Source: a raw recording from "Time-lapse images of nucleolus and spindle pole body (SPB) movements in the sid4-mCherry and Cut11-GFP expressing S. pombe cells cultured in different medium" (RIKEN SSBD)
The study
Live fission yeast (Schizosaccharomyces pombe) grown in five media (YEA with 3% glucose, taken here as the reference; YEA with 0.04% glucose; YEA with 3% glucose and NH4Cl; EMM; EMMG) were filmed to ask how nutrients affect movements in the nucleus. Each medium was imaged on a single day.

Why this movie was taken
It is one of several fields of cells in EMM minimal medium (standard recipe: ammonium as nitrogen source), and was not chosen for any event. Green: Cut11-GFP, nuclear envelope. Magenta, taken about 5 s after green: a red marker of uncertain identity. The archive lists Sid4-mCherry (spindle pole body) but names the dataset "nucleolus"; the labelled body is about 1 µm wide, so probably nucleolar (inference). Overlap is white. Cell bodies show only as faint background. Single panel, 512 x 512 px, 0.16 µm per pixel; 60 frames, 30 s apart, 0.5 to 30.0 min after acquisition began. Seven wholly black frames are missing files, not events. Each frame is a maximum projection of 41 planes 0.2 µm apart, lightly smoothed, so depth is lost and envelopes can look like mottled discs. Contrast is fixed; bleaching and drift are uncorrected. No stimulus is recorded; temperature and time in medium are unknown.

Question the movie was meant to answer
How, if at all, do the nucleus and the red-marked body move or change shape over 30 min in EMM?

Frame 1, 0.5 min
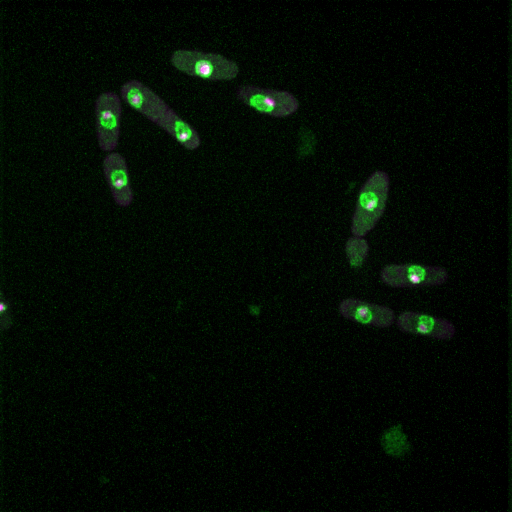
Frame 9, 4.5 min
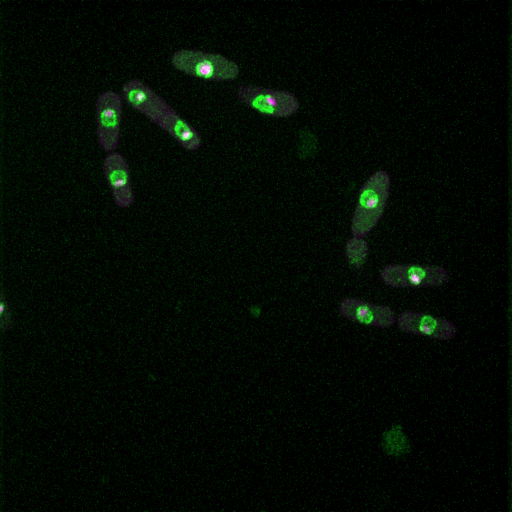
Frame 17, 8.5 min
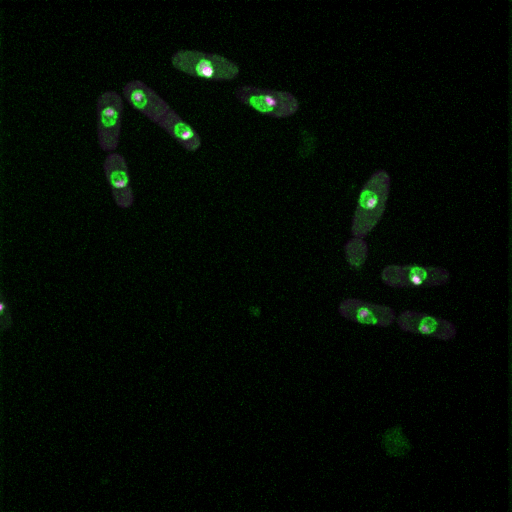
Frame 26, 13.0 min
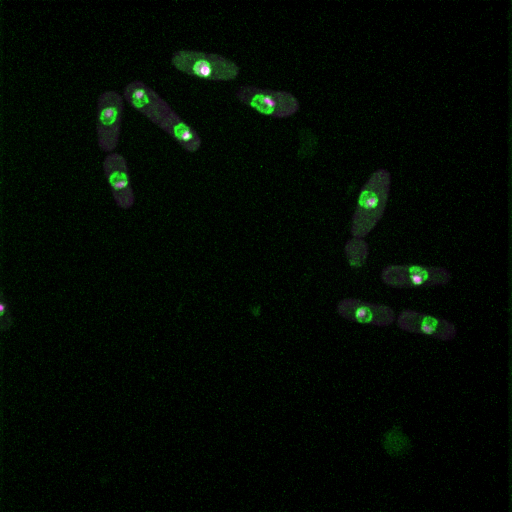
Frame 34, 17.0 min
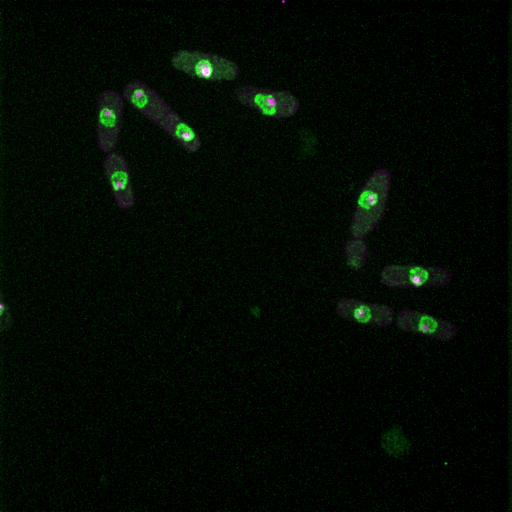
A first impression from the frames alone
A daughter nucleus turns before cell separation until its red body faces the outer tip, mirroring its sister. Seen: the upper daughter's red body starts near mid-nucleus, slightly toward the septum, passes the flank (about 4 min), and sits on the outer, tip-facing side by about 8.5 min, where it stays. The sister's red body and both red bodies in the left end-to-end pair also face outward. Established: in fission yeast anaphase the nucleolus tends to trail behind the leading spindle pole, so it should begin on the septum side. Inference: daughters may undergo a large post-mitotic nuclear turn, bringing the pole side toward the division site, and this daughter was caught late while its sister had finished. This would make the turn a cell-cycle step rather than random rotation. Only one turn is seen and depth is lost.

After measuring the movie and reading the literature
Some daughter yeast nuclei turn around after division
In 5 of 12 fission yeast daughter nuclei followed after division, the red-marked (probably nucleolar) side went from facing the division site to facing the outer cell tip; 6 had not turned outward when filming ended and 1 was unclear, so a turn is possible but is not shown to be a fixed step of division.

The test this claim most needs, 3D imaging with a resolved pole and with microtubules removed, cannot be run here. The test that could be run, whether daughters turn consistently, went against a fixed step: 5 of 12 followed daughters turned outward, 6 did not and 1 was ambiguous.

The single event reported is real. The red body of the upper daughter lay 0.2-0.4 µm on the septum side until about 6.5 min, crossed the middle at 7.5-8 min, was on the outer side by 8.5 min, and stayed there. The change is about 0.9 µm against 0.08 µm frame noise, while the sister and the neighbouring pair stayed steady, which excludes drift and colour offset. The frame with a colour shift, 40, comes later. Cell separation followed at 18.5 min. The final position is oblique, so it mirrors the sister only roughly.

Anaphase cells in other movies support the reader's starting point: red bodies begin on the bridge side. Later, one daughter in EMM field 1, two sisters in one YEA field 9 cell, and, dimly, one in EMM field 7 came to face outward. Of the five turns including the target, two have a measured septum-side start; three starts are by eye. Six daughters stayed septum-side or lateral, one of them still so as its cell pinched apart, and one drifted toward the outer side and back. In end-to-end pairs, 20 of 40 nuclei faced outward, 9 inward and 11 sideways: perhaps a lean, not formally tested.

In the target, the turn coincided with the nucleus moving about 0.5 µm from its tip. This link is not general: other pairs moved together without turning, and one daughter faced outward without approaching its sister.

I therefore favour variable reorientation of daughter nuclei from a septum-facing start; a biased turn linked to re-centring is possible but not shown. Five in 12 is no more than unbiased wandering might give. Seen: the red body changes side in projection. Untested: rotation of the whole nucleus, pole side inward, and mechanism. The projection hides depth, so movement within the nucleus remains possible, and the red marker is unconfirmed.

The record has no paper text. The nearest paper opened, PMC10173738, models torque and pole angle in nuclei centring before division. What remains is a handful of counted post-division examples. Hagan and Yanagida 1997, not retrieved, may already describe pole-led return.

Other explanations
1. A biased but asynchronous outward turn tied to re-centring (about 25%). For: target turns while leaving the tip; YEA late cell, sister spacing 11.0 to 9.8 µm with both turned; outward lean of pairs. Against: YEA S pair moves together, 10.1 to about 8 µm, with S_lo still septum-side; YEA anaphase pair 8.6 to 7.5 µm with neither outward; EMM_field1 9.1 to 8.6 µm with only one turned; EMM_field7 right is outward with no approach, 9.1 to 9.3 µm.
2. The red body moves inside a non-rotating nucleus (about 10%). For: the projected path runs near the centre. Against: nucleoli are normally envelope-associated (established knowledge). The maximum projection cannot exclude it.
3. Artefact of drift, colour offset, segmentation or projection for the target event (<2%). Against: sister and neighbours steady in the same frames; two segmentations agree. A projection hides depth and could turn an out-of-plane roll into an apparent slide, but cannot create a 0.9 µm sustained reversal with no movement at all.
4. An obligatory turn completed before separation, the first reader's strong reading (<3%): contradicted by 6 of 12 daughters, clearest in S_lo, still septum-side as its cell pinched apart.

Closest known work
Nearest opened: PMC10173738 (keyword passages only) models microtubule force and torque on the fission yeast nucleus and the angle between the pole vector and the cell axis. Same: nuclear rotation as a variable, same organism. Differs: nuclear centring before division; passages read do not treat post-anaphase daughters or the nucleolus.
PMC8015250 (keyword passages): microtubule pushing, pole oscillation, and actin-cable-dependent nuclear movement toward tips. Differs: translation in interphase; passages read do not report post-mitotic rotation.
PMC8967992 (keyword passages): nuclear pores, nucleolus and poles through mitosis; no orientation-to-septum measurement in the passages read.
Not opened (search openings only): PMC7814194, PMC1993828, PMC2989437; no such turn in the text shown.
Lead from memory, untested: Hagan and Yanagida 1997, cited in PMC8015250, may describe pole-led return of daughter nuclei; a title search did not retrieve it.
Left as possibly new: only direct examples, with counts, of the red body going from septum side to tip side in some daughters.

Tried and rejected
Every separated pair mirrored outward: no. Every followed daughter turns: no, 5 of 12. Turning always accompanies approach of the nuclei: no. The looser segmentation joined bridge remnants to the nucleus; a stricter one did not fully cure this, so YEA S_up (measured outward from the start, septum-side by eye) is called ambiguous, and early bridge-stage values of the YEA anaphase and late cells are not used. EMM_field7 right was not trackable for most of f1-34; its start rests on dim images. Edge_up in YEA field 9 measured outward at the end (+0.70) but its red signal is too weak and it is left out of the 12. The target's sister was already outward at f1, so its turn, if any, was not seen and it is left out; the target itself was not seen in anaphase. Automatic septum position was unreliable before f37 and is not used. No formal test of outward bias was made.

